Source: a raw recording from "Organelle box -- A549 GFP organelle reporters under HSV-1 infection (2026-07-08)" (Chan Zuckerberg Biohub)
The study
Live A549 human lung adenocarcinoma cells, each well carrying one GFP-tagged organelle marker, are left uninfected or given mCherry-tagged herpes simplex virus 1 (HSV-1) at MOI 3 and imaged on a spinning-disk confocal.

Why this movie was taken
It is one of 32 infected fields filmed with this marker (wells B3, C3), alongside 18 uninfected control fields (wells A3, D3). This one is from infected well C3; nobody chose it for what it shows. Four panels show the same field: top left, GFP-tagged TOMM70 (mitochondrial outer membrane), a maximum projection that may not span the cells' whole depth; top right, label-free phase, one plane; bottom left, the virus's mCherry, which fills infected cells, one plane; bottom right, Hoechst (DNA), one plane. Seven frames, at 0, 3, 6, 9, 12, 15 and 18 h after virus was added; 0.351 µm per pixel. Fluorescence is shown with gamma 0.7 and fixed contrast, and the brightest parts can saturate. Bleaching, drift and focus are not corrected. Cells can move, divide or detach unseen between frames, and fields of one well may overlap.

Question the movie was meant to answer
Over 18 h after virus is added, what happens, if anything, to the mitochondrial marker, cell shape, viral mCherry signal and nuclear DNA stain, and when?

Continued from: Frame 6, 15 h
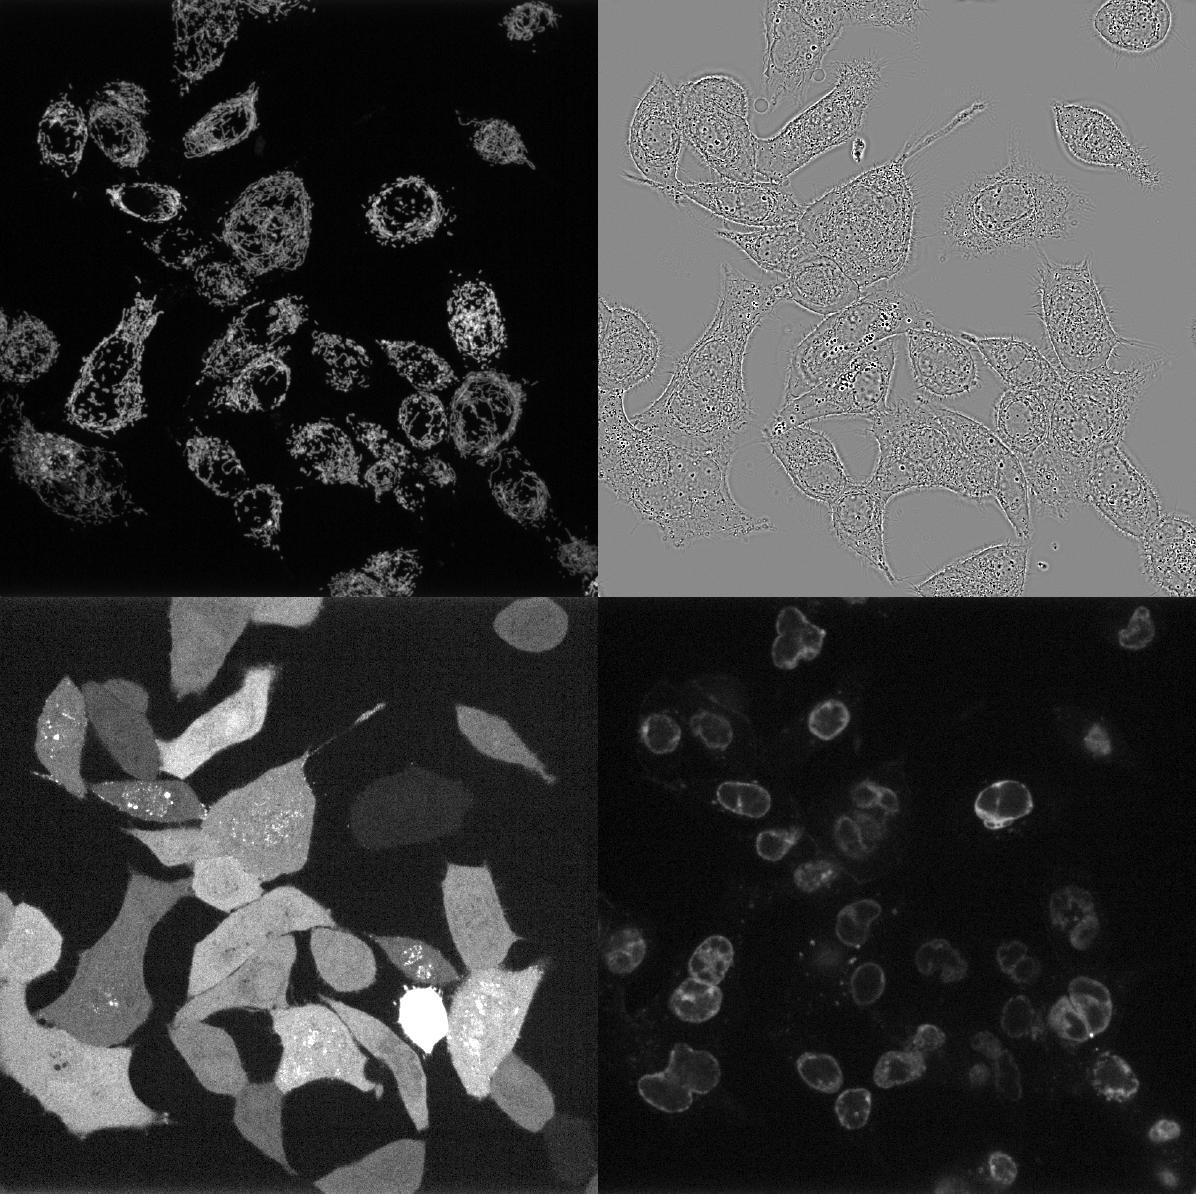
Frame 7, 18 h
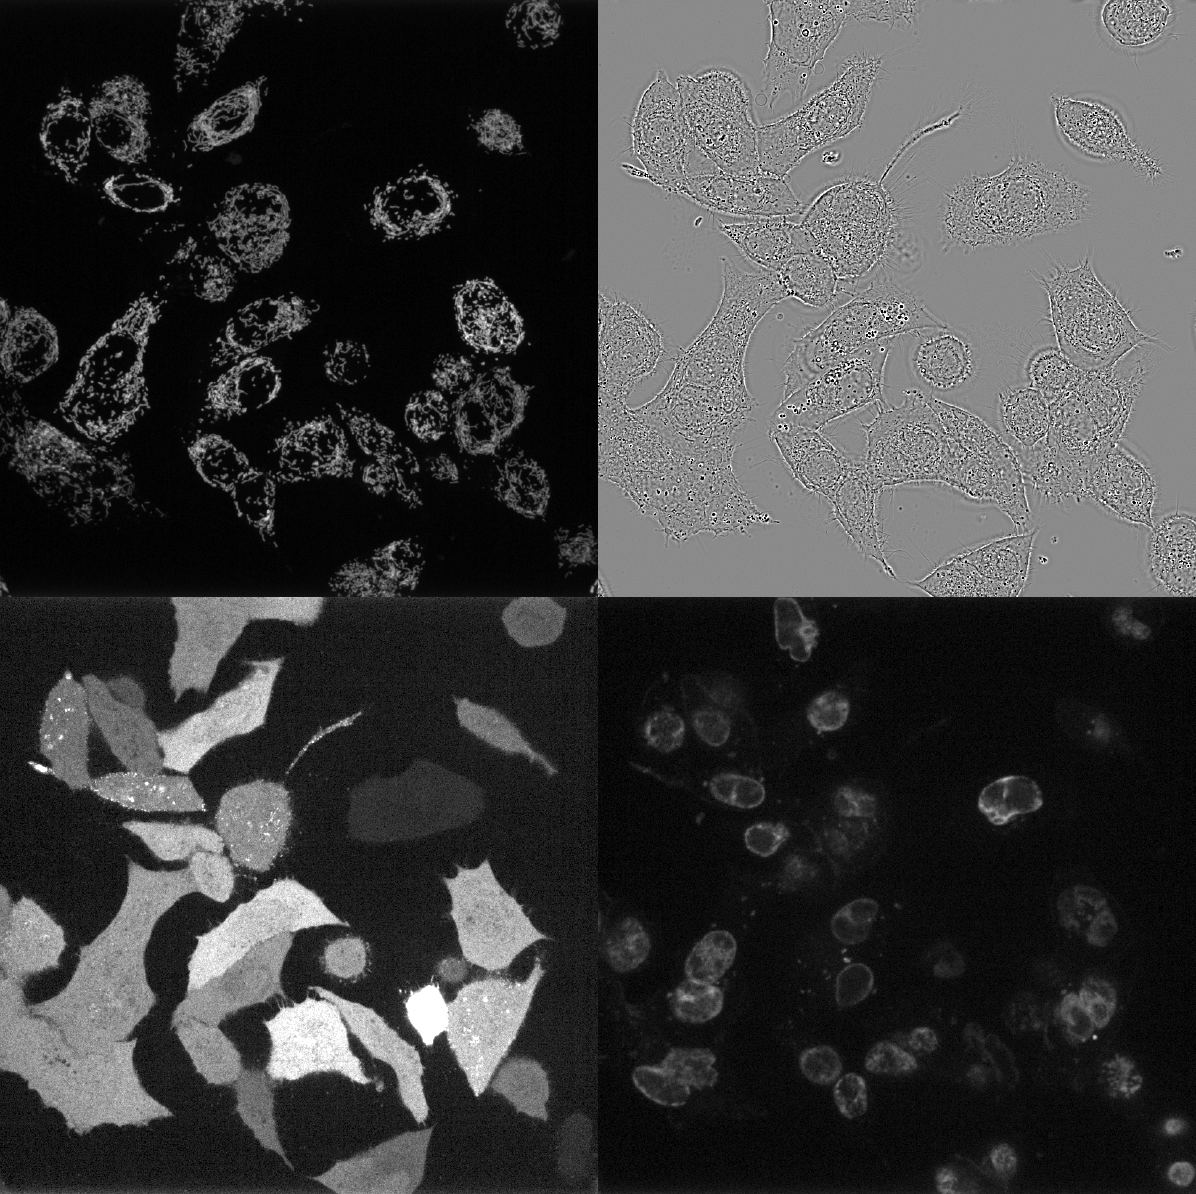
Infected cells are now losing their spread shape in earnest, while viral expression still climbs in some. The tapered, three-nucleus cell has pulled its body into a near-sphere, leaving a thin, mCherry-dotted process; an oval cell in the centre and the small puncta-rich cell near the brightest one have also rounded. The brightest cell itself has shrunk further, to about half its 12 h footprint. Weakening adhesion against actomyosin tension probably drives this. The brightest cell was rounded by 15 h, yet the newly rounded cells had only moderate or low mCherry and other strongly positive cells stay spread, so reporter level alone does not set the timing. Earlier rounding reversed, so this need not be death, and no lysis is evident.

The paired-nuclei cell now nearly matches its immediate neighbours in mCherry. One strongly positive cell lost its puncta as its diffuse signal rose, so puncta can disperse or leave the plane.

TOMM70-positive mitochondria are at their most broken up: short rods and dots dominate many spread cells, including the barely positive flat one, and crowd into the rounded bodies, while a few cells keep tubules. Rimmed Hoechst persists in flat nuclei, including the barely positive cell's; blur in rounded cells probably reflects lifting.

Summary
HSV-1 brings its genome into the nucleus, where viral transcription and DNA replication reorganise host chromatin while viral products alter the cytoplasm. At 0–3 h these A549 cells showed no mCherry, but some had already contracted and TOMM70-marked tubules had lengthened in several. At 6 h faint mCherry filled about a dozen cells as islands loosened. By 9 h most cells were positive, and nuclei increasingly showed Hoechst-rich rims around darker interiors, probably because replication compartments displaced host DNA. Expression was nearly universal by 12 h and kept rising in many cells to 18 h, though one flat cell stayed barely positive. Three groups of neighbouring cells probably fused, at 3–6, 6–9 and 9–12 h. Mitochondria kept long tubules through 9 h, then shortened, until short rods and dots dominated many cells at 18 h. Several cells that rounded early re-spread; others rounded at 15–18 h, with no obvious lysis. Infection thus advanced unevenly, and reporter strength alone predicted neither nuclear change nor rounding.

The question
This movie, set beside three uninfected and two other infected fields, answers much of it. Viral expression: no mCherry at 0 and 3 h, faint at 6 h, widespread at 9 h and mostly stronger by 15–18 h. Nuclear DNA: a first nucleus clumps at 6 h, rims appear at 9 h and mark most in-focus nuclei by 15 h; chromatin unevenness roughly doubles here and stays flat in controls. Hoechst dimming is mostly not viral, since control nuclei also lose over half their brightness by 18 h, against about two thirds here. Shape: cells shrink from about 67% to 55% of the field, mostly by 6 h, whereas control cells spread and divide to over 90%. Nuclei nearly double in two control fields and rise by about half in the third, but do not increase here, so proliferation has apparently stopped. TOMM70: lengthening at 3–6 h then shortening from about 9–12 h recurs in all three infected fields and not in controls. Uninfected cells therefore do not explain these changes, though inoculum effects remain possible.

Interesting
1. The isolated flat cell is barely mCherry-positive at 15–18 h, yet its chromatin is strongly displaced and its nucleus has enlarged. Viral replication may be uncoupled from reporter expression. The mismatch is clear, its cause is not. Staining ICP8 and viral DNA after live tracking would test it.

2. Three groups of neighbours appear to fuse: the tapered cell gains a third nucleus by 6 h, two cells beside the brightest merge by 9 h, and the left-hand pair by 12 h. Each ends with one even mCherry outline and one mixed mitochondrial network, and another infected field shows a similar multinucleate cell. A touching control pair kept distinct networks through 15 h. Confidence is moderate, since the membrane is unlabelled and some cells may have been binucleate. Membrane labelling, mixed-colour cells and blocking gB or gD would test fusion.

3. Cells contract and round by 3–6 h, some before visible mCherry, then several re-spread. Contraction recurs in the other infected fields but not in controls, so handling alone is unlikely; it could be an entry or early-gene response. Compare UV-inactivated virus with frames every few minutes, then inhibit ROCK to test actomyosin tension.

